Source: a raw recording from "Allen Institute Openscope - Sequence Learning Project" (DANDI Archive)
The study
Head-fixed mice on a running wheel passively watch three 2 s greyscale natural movie clips (A, B, C; close-ups of mice and their surroundings) while two-photon imaging covers four visual cortical areas at two depths each. Random-order sessions come before and after training in the fixed order A-B-C. The study asks whether neurons come to predict a learned sequence, and whether this is common to several areas.

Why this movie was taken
It is one of many routine recordings, not chosen for its content, so it may be uneventful. It covers repeats 210-220 of 500, 21 min into a training session, with one earlier training session on record. Mouse 690567: male, 144 days, Cux2-CreERT2;Camk2a-tTA;Ai93(GCaMP6f). Lateromedial visual cortex (LM), 167 µm deep; GCaMP6f in upper-layer excitatory neurons brightens when a cell fires. Left: fluorescence, fixed contrast. Right: same field as dF/F against each pixel's clip median, 0% black to +34% white, extra smoothing, dim pixels damped; flickering speckle is noise. 142 frames, 0-59.32 s, about 0.42 s apart, each averaging 4 raw frames; 1.21 µm pixels. Motion-corrected by the authors; no bleaching correction. Clips run back to back: C at 0.8 s, A 2.8, B 4.8, and so on every 2 s. Running: 2 cm/s in the first 3 s, 1 in the last bin, otherwise 0.

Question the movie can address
Which cells, if any, change brightness, when, and does this relate to the clips or running?

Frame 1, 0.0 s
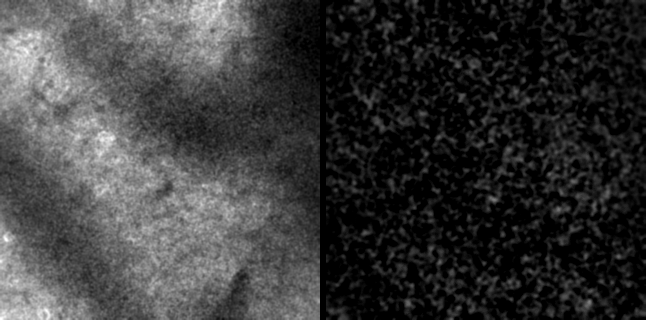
Upper-layer pyramidal neurons of the lateromedial visual area are being filmed in an awake mouse while clip B plays, shortly before C begins, and none is clearly firing strongly. These Cux2-lineage cells receive input from primary visual cortex and other areas and exchange signals locally and with other visual areas. Spikes open calcium channels, and calcium binding brightens GCaMP6f within tens to hundreds of milliseconds, with decay over several hundred more. Each 0.42 s frame therefore captures bursts better than single spikes.

Most baseline fluorescence is a diffuse haze, expected from densely packed dendrites and axons. A few cell bodies stand out as small bright rings because the indicator fills the cytoplasm and is largely excluded from the nucleus. The broad dark diagonal bands are probably shadows of surface vessels, whose blood absorbs light, so activity beneath them will be harder to detect. The narrower dark wedge may be a vessel nearer the focal plane.

The dF/F map shows speckle with no convincing soma-sized transient; a slightly raised, diffuse patch could be weak neuropil activity or noise. The mouse is moving slowly, so early changes could reflect arousal or locomotion as well as vision. The experiment asks whether repeating A-B-C teaches these neurons to anticipate the next clip.

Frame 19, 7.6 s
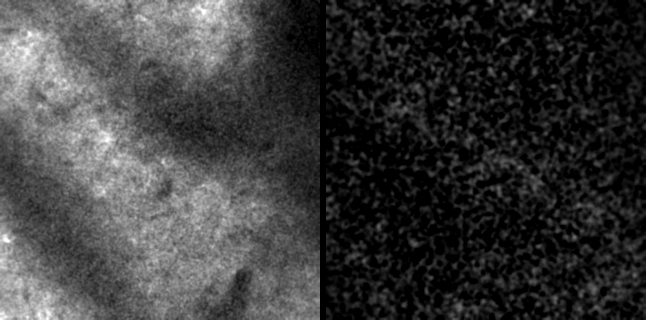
Neurons fired in turn over these 7.6 s, apart from one small shared moment in A, and the field is quiet again 0.8 s into the next clip C. Two somata fired strongly as the first C began; by 0.5 s into it one was gone, the other was fading and a third had brightened, and by 2.5 s a different cell was active. At 4.2 s, 1.4 s into A, about five scattered neurons were bright together, the strongest at the edge of a vessel shadow and another well to the right. The longest-lasting activity began by 4.6 s, still in late A, in a cell near the upper edge. It dropped out at 5.5 s, fired again in B, strongly at 6.3 s when a second upper cell had joined, and both were near baseline by 7.2 s.

The upper-edge cell's two bouts probably reflect repeated spiking, since one burst's calcium would have been cleared sooner. Sparse firing is usual in upper-layer pyramidal cells, which are held back by strong inhibition. Different cells may prefer different moments of a clip, but one pass cannot separate that from spontaneous firing or prediction. The A group and the upper-edge bouts came after running stopped, so they did not need locomotion.

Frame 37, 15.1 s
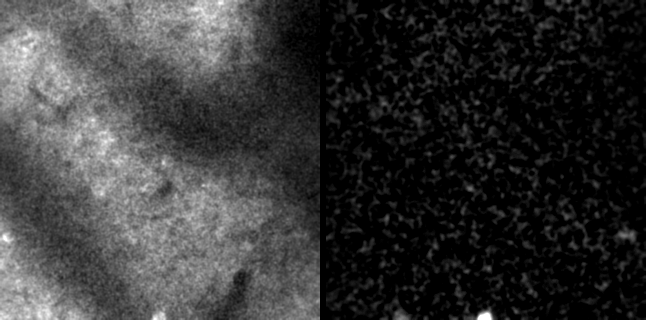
At 10.1 s, 1.3 s into clip A, about ten scattered neurons were bright together, the most co-active moment so far. The upper-edge neuron was strong, and another glowed even at the edge of a vessel shadow. At 8.8 s, as A began, only a few faint somata stood out. At 10.5 s several were still raised and an upper-left cell had become bright, and by 11.4 s the group was near baseline, so this was probably a brief shared burst.

Their separation across the field suggests common input, perhaps a feature of A or a momentary rise in arousal. The shadow-edge cell and a right-side cell had also fired together 1.4 s into the first A, and the upper-edge cell just after, so part of this group may be driven by the second half of A, though two passes are few. Running was zero, so locomotion is unlikely.

At 12.2 s, 1.4 s into B, an upper-right cell and one beside the small central vessel were active. Late in B (12.6 s), fluorescence dipped by about 4% across the field with fine detail no less crisp, so quieter neuropil is likelier than a focus shift. At 14.7 s, late in C, one lower-edge cell was weakly raised; by 15.1 s, just into A, a different cell at that edge is strongly active.

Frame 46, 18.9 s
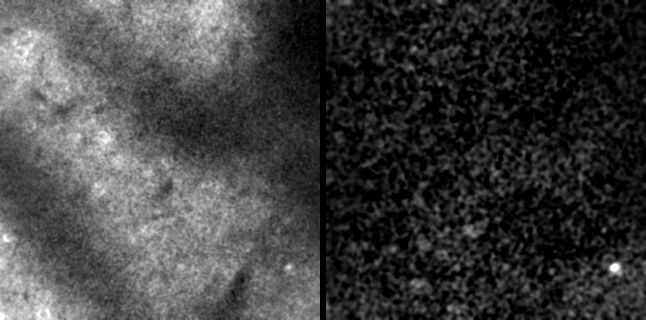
Neurons fired one or a few at a time through the rest of A and all of B; the wide co-active burst of the previous A did not return, but two of its members did. The lower-edge cell was dark again by 16.0 s, when a lower-left cell was strongly active and the cell at the vessel-shadow edge more weakly. At 16.4 s the lower-left cell was fading while three others, one upper left and two on the right, were bright. All had faded or nearly so by 16.8 s, when another right-side cell had taken over. Such quick turnover fits brief bursts in different cells.

The shadow-edge cell has now fired 1.2–1.4 s into three consecutive As, and one of the right-side cells 1.3–1.7 s into the same three. The upper-edge neuron that was strong at 10.1 s stayed silent. A is therefore better read as driving particular cells at particular moments than as triggering a population burst, although three passes are few. A lower-right cell brightened between 17.7 and 18.1 s, before C began, and stays bright 0.1 s into C. That could be late-B drive, spontaneous firing or anticipation. The haze has also been lower through most of each A than elsewhere, by about 2%, which suggests clip-related neuropil activity.

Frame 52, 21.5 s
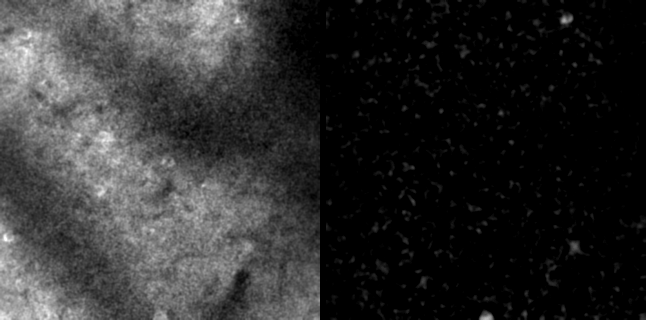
Activity passes quickly between separate neurons through clip C and into A. The lower-right cell that was bright as C began fades by 19.4 s and is gone by 19.8 s, so its spiking probably stopped early in C. At 19.8 s, about 1 s into C, two somata at the left edge are strongly active and several weaker cells join, a small co-active moment that has dispersed by 20.2 s. A cell beside the narrow vessel wedge then rises at 20.2 s, peaks at 20.6 s and is only faint by 21.5 s, consistent with a late-C burst followed by calcium clearance. At the previous C-to-A change it was only weakly raised.

A lower-edge cell is bright at 21.0 s, 0.2 s into A, and weaker at 21.5 s. It lies at the same place as the cell that fired 0.3 s into the previous A, which hints at a repeatable C-to-A or early-A response, though two strong passes cannot exclude chance. Running is zero.

At 21.5 s the haze darkens across the field. A similar drop has come about 0.5–0.7 s into every A so far, and fine detail stays sharp, so a clip-driven lull in neuropil activity is likelier than a focus shift.

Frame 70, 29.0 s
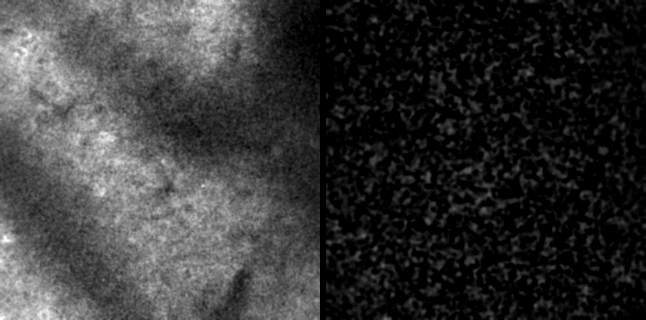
Neurons fire sparsely across two clip boundaries, several of them at clip times they have used before. At 21.9 s, 1.1 s into A, the shadow-edge cell fires with a more central one, and at 22.3 s the right-side cell is strong; both the shadow-edge and right-side cells have now fired in the second half of four consecutive As. At 24.0 s, 1.2 s into B, the upper-edge cell and the lower-right cell are active, with a small bright spot nearby that may be a dendrite. The cell beside the small central vessel then fires powerfully at 24.4 s, 1.6 s into B, as it did more weakly at 12.2 s. The lower-right cell peaks at 24.8 s as C begins and fades over the next second, repeating its previous B-to-C activity, while the upper-edge cell brightens again at 25.7 s.

The cell beside the vessel wedge is only weakly raised at 26.5 s, 1.7 s into C, near the time of its strong burst in the previous C, so its clip-locking remains a hint. A left-centre cell with a ring-shaped soma rises at the same time and peaks at 27.3 s, 0.5 s into A.

At 27.8 s only faint somata remain, so A again brings no population burst, but at 28.2 s the right-side late-A cell fires once more. No cell is clearly active 0.2 s into B.

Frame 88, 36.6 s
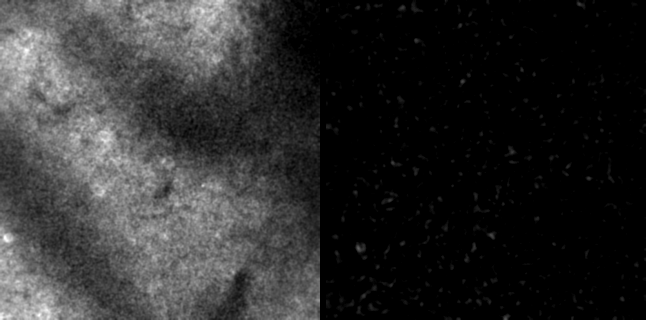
Activity stays sparse, with single neurons taking brief turns. The cell beside the small central vessel fires strongly at 30.3 s, 1.5 s into B, at nearly the same clip time as at 12.2 and 24.4 s. At 30.7 s, as B ends, about six other scattered cells are bright together. The central cell stays silent in the next B, so its late-B response is repeatable but not reliable. There, at 35.8 s, a separate neuron about 27 µm away on the other side of that vessel fires 1 s into B.

A cell at the upper edge is strong at 32.0–32.4 s, 1.2–1.6 s into C, as at 26.1 s in the previous C. At 32.8 s, as C gives way to A, the wedge cell is weakly raised, as it was late in the previous C, along with two lower-edge cells. This strengthens the hint of clip-locked firing, though not of prediction. At 34.1 s, 1.3 s into A, only about four scattered cells are weakly active; by 34.5 s the right-side cell fires in late A for the sixth pass running.

A lower-left cell fires strongly 0.5 s into B (35.3 s), as it did at 17.2 s, but is dark by 36.6 s. The haze again falls in A, rises after B begins and dips as B ends, which suggests neuropil activity following the clips.

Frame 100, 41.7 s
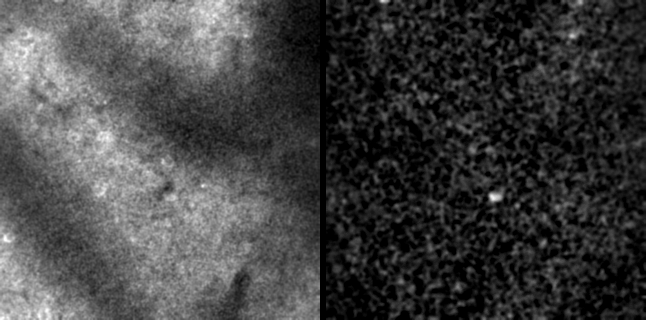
Neurons again take brief turns from C through A into B, without a population burst. The wedge neuron fires strongly at 38.7 s, 1.9 s into C, after being dark at 38.3 s, and has mostly decayed by 39.1 s. It has now been active near four consecutive C-to-A changes, two strong and two weak. The rise precedes A, so A's own images did not start it, but late-C drive and anticipation remain inseparable. An upper cell and a left-side one were active at 38.3 s. The ring-shaped left-centre cell then fires strongly 0.3 s into A (39.1 s), near its time in the A before last.

At 40.0 s, 1.2 s into A, an upper-edge cell fires strongly with two weaker neurons; it lies about 70 µm from the upper-edge cell of 10.1 s, so it is a different neuron. At 40.4 s an upper-left cell is strong and the right-side late-A cell fires for the seventh A in a row. The upper-edge cell seen at 10.1 s is bright as B starts.

At 41.7 s, 0.9 s into B, a neuron beside the small central vessel is active. It matches the cell of 35.8 s, 1 s into the previous B, not the one of 30.3 s, so a mid-B response is possible. With running at zero, locomotion cannot explain these bursts.

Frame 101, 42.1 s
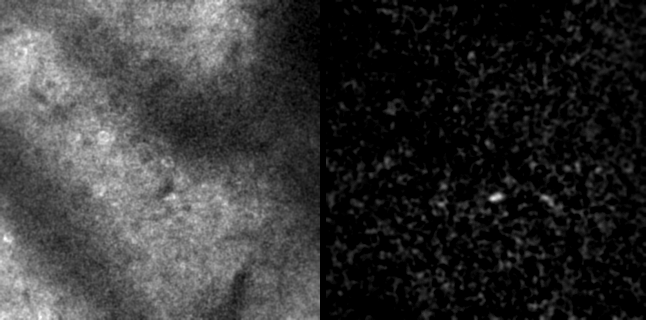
The neuron beside the small central vessel keeps firing, or at least holds its calcium high, into the second half of clip B. Its soma is nearly as bright at 1.3 s into B as at 0.9 s, so renewed spiking is more likely than decay from one brief burst. A weaker, elongated source has appeared to its right, perhaps a second cell or a dendrite. The faint upper-edge and upper-right signals have faded.

This is not the cell seen 1.5 s into B at 30.3 s, which lies about 27 µm away across the vessel. It is at the position of the neuron that fired 1 s into the previous B, at 35.8 s. The vessel thus has two B-active neighbours, one earlier in the clip and one later, and this one has now repeated in two consecutive Bs, though chance remains possible.

The haze has dropped by 3–4% within one frame while fine detail stays equally crisp. Fluorescence has fallen in the second half of earlier Bs too, so a clip-related lull in neuropil activity is likelier than a focus shift. Running remains zero.

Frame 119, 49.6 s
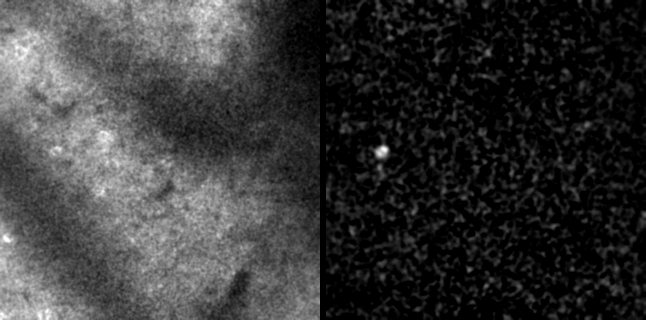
Neurons again fire in turn from late B through A to the next C, and some return at similar clip times. The central cell is dark by 43.3 s, 0.5 s into C, when a soma with a clear resting ring fires strongly and one to its left weakly. At 43.8 s, 1 s into C, about six scattered neurons are bright together, the widest shared moment of this stretch. At 44.6 s, 1.8 s into C, the wedge cell is strongly active with another at the left vessel shadow. This fifth consecutive pass near late C or the C-to-A change makes chance less likely, but late-C drive explains it as well as anticipation.

At 45.9 s, 1.1 s into A, an upper-edge cell fires strongly; it is the one active at 40.0 s, not the one of 10.1 s, so a mid-A response is possible. The right-side late-A cell, active in the first seven As, is silent in this one. B begins quietly. At 48.0 s, 1.2 s into B, the central neuron seen at 41.7 s is active again, and its neighbour across the vessel is weakly raised at 48.4 s, while an upper-left neuron fires across both times. Both central cells thus remain candidates for B-timed firing.

At 49.6 s, 0.8 s into C, the left neuron that was weak early in the previous C is active again, more strongly; the ringed soma beside it is not.

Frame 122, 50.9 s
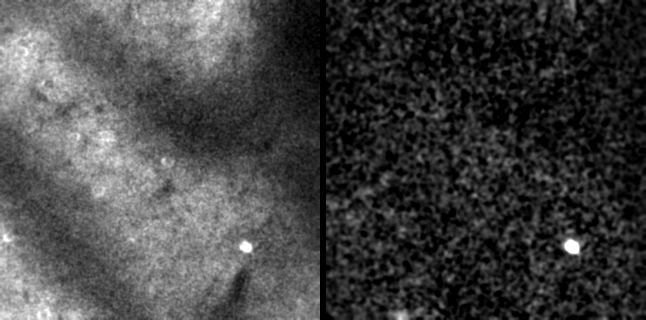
The neuron beside the narrow vessel wedge fires another powerful burst late in clip C, one of its strongest. It is dark 1.3 s into C, jumps past the +34% ceiling of the dF/F map by 1.7 s (50.5 s), and is still saturated 0.1 s into A, whereas earlier bursts had already begun to decay by then. Many spikes packed into less than half a second probably drove the rise, and firing may have lasted longer this time. This is the sixth consecutive pass with activity near late C or the C-to-A change, with variable strength. The rise precedes A, so A's own images did not trigger it; late-C images or anticipation of A both remain possible.

Two weaker sources at the left vessel shadow join it at 50.5 s and are gone at 50.9 s. A left-side cell also accompanied it in the two previous passes, but at other places, so these are different neurons rather than a fixed small group. A lower-edge cell is weakly active too, in the same place as at 14.7, 32.8 and 38.7 s, also around the C-to-A change. The early-C left neuron was already dark by 50.1 s.

The haze rises by about 4% at 50.9 s without resting detail becoming sharper than its brightness predicts, so a brief rise in neuropil activity is likelier than a focus shift. Running is zero.

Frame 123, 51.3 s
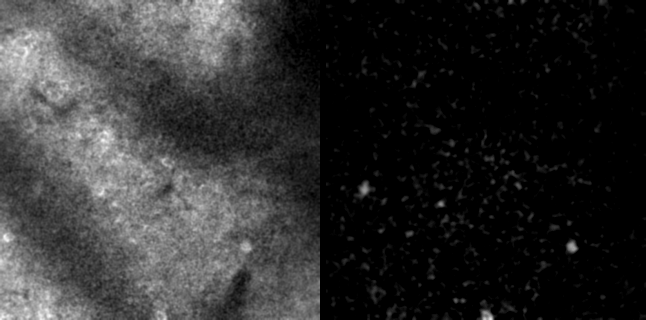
The wedge neuron has largely stopped its burst and is clearing calcium 0.5 s into clip A. Its soma falls from beyond the dF/F ceiling to a moderate level within one frame, still above baseline, as expected for GCaMP6f decay after spiking ends or slows sharply. Its activity therefore spans the C-to-A change without being sustained by A, which fits either late-C drive or anticipation.

Two other neurons are now moderately active: one in the left vessel shadow and one at the lower edge, whose ring-shaped soma is visible. The latter is not the weak lower-edge source of 50.9 s, which has faded. It lies at the position of the cell that fired strongly just after A onset at 15.1 and 21.0 s, so an early-A response of varying strength is plausible.

The haze darkens everywhere at once, by 6–7%, reversing the previous rise. A drop within the first second of A has followed A onset in nearly every pass, and fine detail is not lost, so quieter neuropil under this part of A is likelier than a focus shift. The wedge cell's drop is far larger than this background change and cannot be explained by it. Running remains zero.

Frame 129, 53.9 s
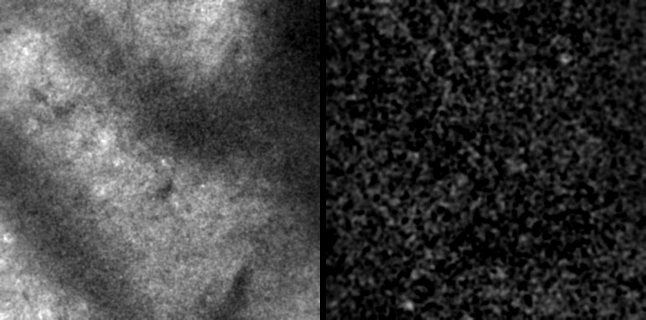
Neurons keep taking brief turns through the rest of A and into B, without a shared burst. The wedge cell and its two companions are dark by 51.7 s, so the calcium left from the C-to-A activity has cleared. An upper cell then fires 0.9 s into A, with a weaker one at the lower right, and a different upper-right cell fires at 1.4 s. The shadow-edge cell, strong in mid-A during the first four passes and weaker in the next few, is no longer clear, and the right-side late-A cell is silent for the second A running. Late A is nearly silent. These cells' A responses are therefore repeatable over many passes but not fixed.

A lower-left neuron fires strongly 0.6 s into B (53.4 s) beside a weaker source, and is faint by 53.9 s, as after a short burst. It is at the position of the cell that fired 0.4–0.5 s into B at 17.2 and 35.3 s, so an early-B response is likely but intermittent, since the previous B began quietly.

The haze rises across the field from 53.4 s, with running at zero. It has risen about 0.5–1 s into every B so far, and its low level in A also recurs, so neuropil activity following the clips is likelier than focus changes.

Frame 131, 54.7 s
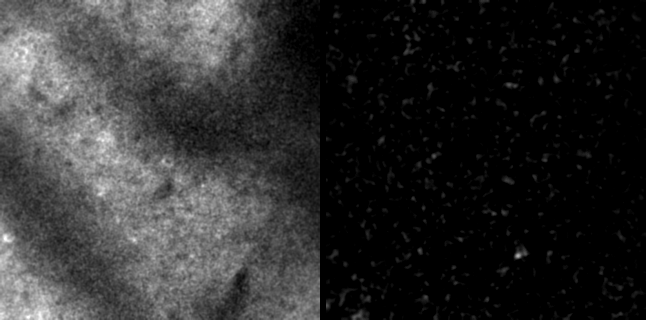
Four separate neurons fire together 1.5 s into clip B, then fade before C begins. At 54.3 s an upper-right soma reaches the dF/F ceiling, with moderate transients in an upper-left cell, a lower-left cell and one beside the small central vessel. Only an upper-right cell and the lower-left one were faintly raised at 53.9 s, and the upper-right source was a different neighbour. Most of the firing therefore began within about half a second, perhaps from shared late-B input or chance overlap. The lower-left cell is the earlier B responder or a close neighbour, so it may have burst twice.

The central neuron is the one that fired 1.4–1.6 s into B at 12.2, 24.4 and 30.3 s and weakly at 48.4 s, not its neighbour across the vessel seen at 41.7 s. The upper-right cell was also active 1.4–1.5 s into B at 6.3 and 12.2 s. Both look like late-B responders that skip some passes.

By 54.7 s, just before C, only a lower-central spot remains. The haze drops by about 5% while fine detail is no sharper or softer, so a late-B lull in neuropil activity is likelier than a focus shift, and the loss of firing is probably real.

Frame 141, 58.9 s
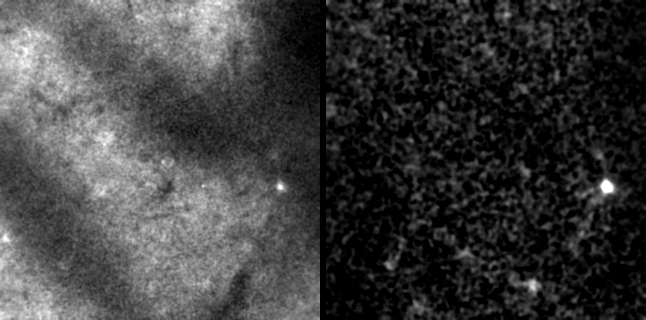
The neuron beside the narrow vessel wedge fires another powerful burst around the C-to-A change. It is dark 1.2 s into C (56.0 s), clearly active at 56.4 s, saturates the dF/F map by A onset (56.8 s), remains strong 0.8 s into A, and is faint at 1.3 s. This is the seventh consecutive pass with activity near this point. Its signal outlasts the previous pass, so a larger calcium load or some spiking into A is likely. That makes a timed response credible but still does not separate late-C drive from anticipation.

Other neurons take brief turns, several at familiar clip times. A lower-left cell fires 0.8 s into A, as at 3.4 and 33.7 s, and an upper-right cell at 1.3 s repeats its response of the previous A. At 58.5 s, 1.7 s into A, the right-side late-A cell returns after two silent passes. By contrast, the upper-edge cell that had fired in mid-A at 40.0 and 45.9 s fires 0.7 s into C this time. A right-side neuron is strong 0.1 s into B, so its spiking probably began late in A; it was last clear at 16.8 s, also at B onset.

The haze rises at 58.9 s, as it often does early in B. Slow running is recorded near the end, so arousal or locomotion could contribute.

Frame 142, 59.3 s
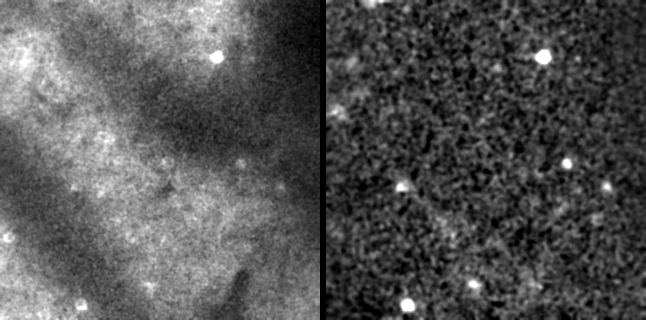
At least six scattered neurons become active together 0.5 s into clip B, the most co-active moment since 10.1 s. An upper-right soma goes from baseline past the dF/F ceiling within one frame, and a lower-left cell is also strong, with four clear others on the left, right and lower field and a few faint ones at the edges. The right-side neuron from B onset has fallen sharply, so its burst is over.

The lower-left cell has now fired 0.4–0.6 s into B at 17.2, 35.3, 53.4 and 59.3 s, with weaker rises in two other Bs, which makes an intermittent early-B response fairly secure. The upper-right cell is not the one that saturated 1.5 s into the previous B, which lies about 30 µm away; it matches the one active early in C at 55.1 s, so its timing shows no clip preference. Slow running coincides, so arousal or locomotion could explain the shared firing.

The haze climbs further, to about 8% above its usual level, the highest in the movie. It rises early in every B, but never this far, so extra neuropil activity with arousal is plausible, although one event cannot show it. Fine detail does not sharpen, which argues against a focus shift. The movie ends with the wedge cell one of several neurons that fire at consistent clip times, prediction untested.

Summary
Upper-layer pyramidal neurons of LM fired sparsely, as strong local inhibition usually ensures. GCaMP6f reported brief bursts, usually in a few cells at a time and often cleared within about a second; many single spikes were probably missed (PMC8060029). Wider firing was occasional: about five cells at 4.2 s, ten at 10.1 s, six at 19.8, 30.7 and 43.8 s, four at 54.3 s and at least six at 59.3 s.

Several neurons repeatedly chose the same moment of the A-B-C cycle. A right-side cell fired 1.3–1.8 s into A in eight of ten As. The wedge cell fired around the C-to-A change, strongly at 20.6, 38.7, 44.6, 50.5 and 56.8 s and weakly at 14.7, 26.5 and 32.8 s. A lower-left cell fired early in B (17.2, 35.3, 53.4, 59.3 s). Two neurons 27 µm apart across a small vessel took mid-B (35.8, 41.7, 48.0 s) and late B (12.2, 24.4, 30.3, 54.3 s). The field-wide haze also followed the clips, low through most of A and high 0.5–1 s into B. With sharpness steady, neuropil activity is likelier than focus shifts.

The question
The movie answers most of it. Cells clearly change brightness, and many do so at consistent clip times: of about 100 sites with transients, 36 kept a preferred time at the 1% chance level, against 5 of 100 random positions. Clip timing explains 46% of the haze variation, with similar profiles in the two halves of the minute. In other work, layer 2/3 neuropil is more reliably visually driven than somata (PMC5519560).

The fixed order cannot separate late-C drive from anticipation of A, so prediction is not tested. Upper-layer V1 activity can rise when an expected stimulus is omitted (PMC10849505), but nothing is omitted here. Most bursts occurred at zero running, so locomotion was not required. The shared firing and highest haze at 59.3 s coincided with slow running, but one event shows no relation.

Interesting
1. Two cells drifted in opposite directions. The shadow-edge cell's mid-A response fell from about 40% in the first two As to 22–25% in the next two, about 12% in the next four and nothing clear in the last two. The wedge cell was at most weak at the first three C-to-A changes and strong in five of the next seven, with peak heights that are lower bounds because the display saturates. Overall fluorescence fell only about 1%, so bleaching does not explain this. Adaptation, slow arousal changes or chance selection could. Plot both over all 500 repeats with pupil size.

2. The haze falls within the first second of every A. Light leaking from the monitor is unlikely: the change is smaller where vessels shade the tissue, and a V1 recording from another mouse shows equally strong clip-locking with a different profile. The haze may therefore report shared input to LM. Random-order sessions in this mouse would show whether the dip belongs to A or to the C-to-A step.

3. The wedge cell and the early-A lower-edge cell are active together at 21.0–21.5, 51.3 and 57.2 s, but their response sizes are almost uncorrelated over ten passes (r about 0.1). They probably share timing rather than form a chain. Lagged correlations over all repeats would decide.

